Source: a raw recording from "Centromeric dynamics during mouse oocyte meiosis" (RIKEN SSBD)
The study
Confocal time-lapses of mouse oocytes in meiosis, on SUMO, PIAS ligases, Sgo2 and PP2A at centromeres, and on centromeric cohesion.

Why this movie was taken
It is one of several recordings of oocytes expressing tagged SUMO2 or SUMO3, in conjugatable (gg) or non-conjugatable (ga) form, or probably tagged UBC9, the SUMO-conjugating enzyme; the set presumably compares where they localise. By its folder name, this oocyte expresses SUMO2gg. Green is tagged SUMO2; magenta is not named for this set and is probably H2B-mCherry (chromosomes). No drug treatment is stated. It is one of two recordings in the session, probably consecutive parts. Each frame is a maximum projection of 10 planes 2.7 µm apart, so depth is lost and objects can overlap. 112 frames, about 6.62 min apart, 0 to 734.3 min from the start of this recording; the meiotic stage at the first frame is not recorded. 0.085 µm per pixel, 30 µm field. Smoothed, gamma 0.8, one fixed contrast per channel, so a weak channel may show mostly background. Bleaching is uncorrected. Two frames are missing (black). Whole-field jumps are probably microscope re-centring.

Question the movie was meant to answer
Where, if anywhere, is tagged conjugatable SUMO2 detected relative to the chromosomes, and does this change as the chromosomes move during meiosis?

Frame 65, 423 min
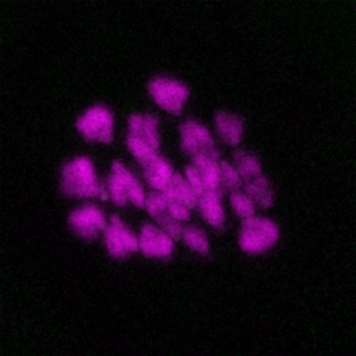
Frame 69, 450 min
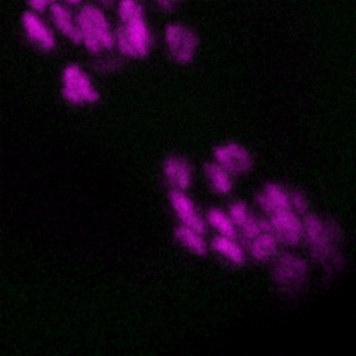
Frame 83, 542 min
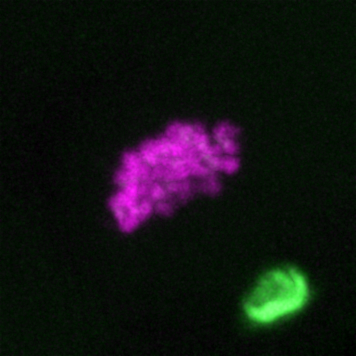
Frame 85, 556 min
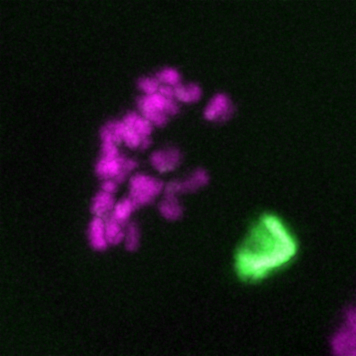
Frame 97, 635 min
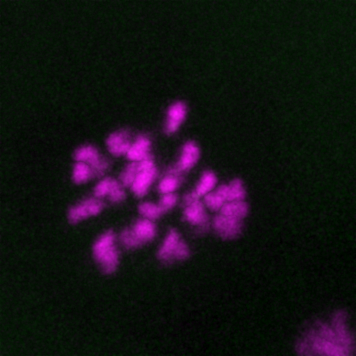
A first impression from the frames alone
A SUMO2-rich body keeps brightening after segregation and remodels into a cap, V and nested bands. Seen: the body brightens severalfold between about 483 and 542 min, well after the sets have parted, and becomes the brightest SUMO2 structure in the movie. It shows nested arcs at 523 min, an angular cap at 542 to 562 min and a stack of curved bands at 582 min. Its apex points toward the second set. Established: mouse oocyte midbodies form a cap bulging toward the polar body [PMC10654508]. Inference: SUMO2 conjugates accumulate on or help shape this cap. The bands could be real layers, microtubule bundles, or one dome sampled in planes 2.7 µm apart, since a maximum projection of such a dome gives nested arcs.

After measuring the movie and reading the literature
SUMO2 builds up late at the oocyte midbody
After a mouse egg cell separates its chromosomes, a 7 µm body of tagged SUMO2 appears between the two sets in all three egg cells examined, from roughly half an hour to an hour later, and in the two cells where it could be measured wholly in view it grew about fourfold brighter.

Untested first: there is no tubulin or MKLP1 marker, no single plane and no SUMO2ga movie, so neither the body's identity nor SUMO2 conjugation is proved.

When this oocyte parts its homologous chromosomes, the space between the sets holds at most a trace of tagged SUMO2. At frame 69, seven minutes after the last metaphase frame, the midzone measures 2.9 against 2.2 elsewhere. About 40 min after division a body appears at the field edge. Wholly in view, it gains 3.6- to 4-fold in integrated signal between 509 and 562 min, while area grows by a third and chromosome signal falls. Saturation makes this a lower bound; the first reader's start at 483 min includes field entry.

The body appears in 3 of 3 SUMO2gg oocytes. The rise is cleanly measured in 2: L21's mean goes up 3.8-fold from +59 to +86 min. L22 brightens from +40 min but is cut by the edge. Not everything agrees. L21's midzone is slightly above its surroundings early on, and its body nearly vanishes at frames 85-87 before returning, probably by leaving the z-range. The 1 SUMO3ga oocyte shows no compact body, but its midzone is poorly covered between +26 and +125 min, the local test missed a visible body in main frame 93, and SUMO3 is another paralogue. Conjugation is suggested at best.

The body is probably the meiotic midbody. In the main oocyte its apex meets the second set; L21 shows a ring with a dark centre. The nearest paper opened, PMC10654508, has MKLP1 at the midzone from anaphase onset, forming a polar-body-facing cap by 1 h that is gone by 2 h 20 min. Here the V appears at +106 to +125 min. Fixed staining agrees with early absence: in anaphase I, SUMO-2/3 is only on chromosomes (PMC11496499). C. elegans SUMO reaches spindle microtubules by late anaphase (PMC6138424). What remains new is late SUMO2 at the mouse oocyte midbody.

Projection could have made the nested bands: 3-4 arcs, seen in 1 of 3 oocytes, are expected from a tilted hollow dome in planes 2.7 µm apart. Oval-to-V-to-bands mixes rotation, saturation and perhaps reshaping. Projection alone is less likely to explain the rise, though entry into the stack cannot be wholly excluded.

The source paper could not be opened, and its Fig. S1C may show the body. Tubulin or MKLP1 with SUMO2gg and SUMO2ga, in fine z-steps from +20 to +120 min, would settle it.

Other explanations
1. The body was always bright and came into view or into the z-stack. For: z matters, as L21 frames 85-89 and main frame 87 show; a maximum projection cannot reveal a body at the stack's edge. Against: midzone in XY view without it early; brightening at modest area growth wholly in field in 2 of 2 measurable oocytes; third agrees. About 0.12.
2. Passive build-up of overexpressed or newly made tagged protein in a translationally active midbody (PMC10654508). For: the SUMO3ga control is weak. Its midzone is clearly in XY view only at about 0 to +26 and +125 to +185 min, z unknown; at frames 82-83 its midzone median is above elsewhere (65 against 29-35), and at frame 110 its maximum reaches 129.7, neither resolving into a body by eye. The same local test also missed the visible body in main frame 93 (maximum 6.2) because the midpoint fell elsewhere, so a negative is not decisive. Different paralogue. Against: no compact body seen in SUMO3ga despite strong cytoplasmic signal. About 0.4.
3. Bands are true layers or microtubule bundles. For: sharp dark lines between them. Against: planes 2.7 µm apart, 3-4 bands, single ring in L21 from another view. About 0.3; undecidable here.
4. Oval to V to bands is active remodelling. Rotation, recentring and saturation can also change the outline; L21 goes ring, arc, lumpy plate. About 0.4.
5. Debris or autofluorescence. Against: same place, stage and size in 3 of 3. <0.02.

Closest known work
Nearest, PMC10654508 (passages read): mouse oocyte midbody cap pointing to the polar body; MKLP1-GFP at the midzone from anaphase onset, cap at 1:00, gone by 2:20, nocodazole-sensitive. Same: place, cap shape, orientation, approximate time. Differs: no SUMO found among passages returned; MKLP1 arrives earlier. Left as new: SUMO2 at this structure, arriving late.
PMC11496499 (passages read): endogenous SUMO-2/3 only on chromosomes in anaphase I while Aurora B is at the midzone. Same: early absence. Differs: no telophase stage in the series described.
PMC6138424 (passages read): C. elegans oocyte SUMO moves from ring complexes to spindle microtubules by late anaphase. Same: late spindle SUMO. Differs: species, ring complexes.
PMC6679583 (passages read): SUMO controls central-spindle proteins in C. elegans anaphase I. Differs: species, early anaphase.
PMC8206635 (review, passages read): cites Feitosa 2018 for SUMO2/3 at centromeres in MI and MII and SUMO1 in spindle assembly and cytokinesis; original not found.
PMC4616058 (abstract only): SENP3 on oocyte spindles. PMC6721559 (abstract only): review of SUMO in spindle organisation.

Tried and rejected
Field entry as sole cause: rejected by using only frames with the body wholly in field (main, L21). An earlier six-fold figure for L21 was dropped because frame 78 was only partly segmented; 3.8-fold from frame 79 replaces it. Display scaling: rejected, cytoplasm rises little and chromosomes dim. Decay after +125 min: not used, because of saturation, black frames 88 and 92 and z-loss. Automatic detection in L22 after frame 104 picks chromosome spots and was discarded. A check maxima include cytoplasmic texture in SUMO3ga. The a check local test fails its positive control in main frame 93, so its SUMO3ga negative is treated as weak. Band count as evidence of layers: rejected.

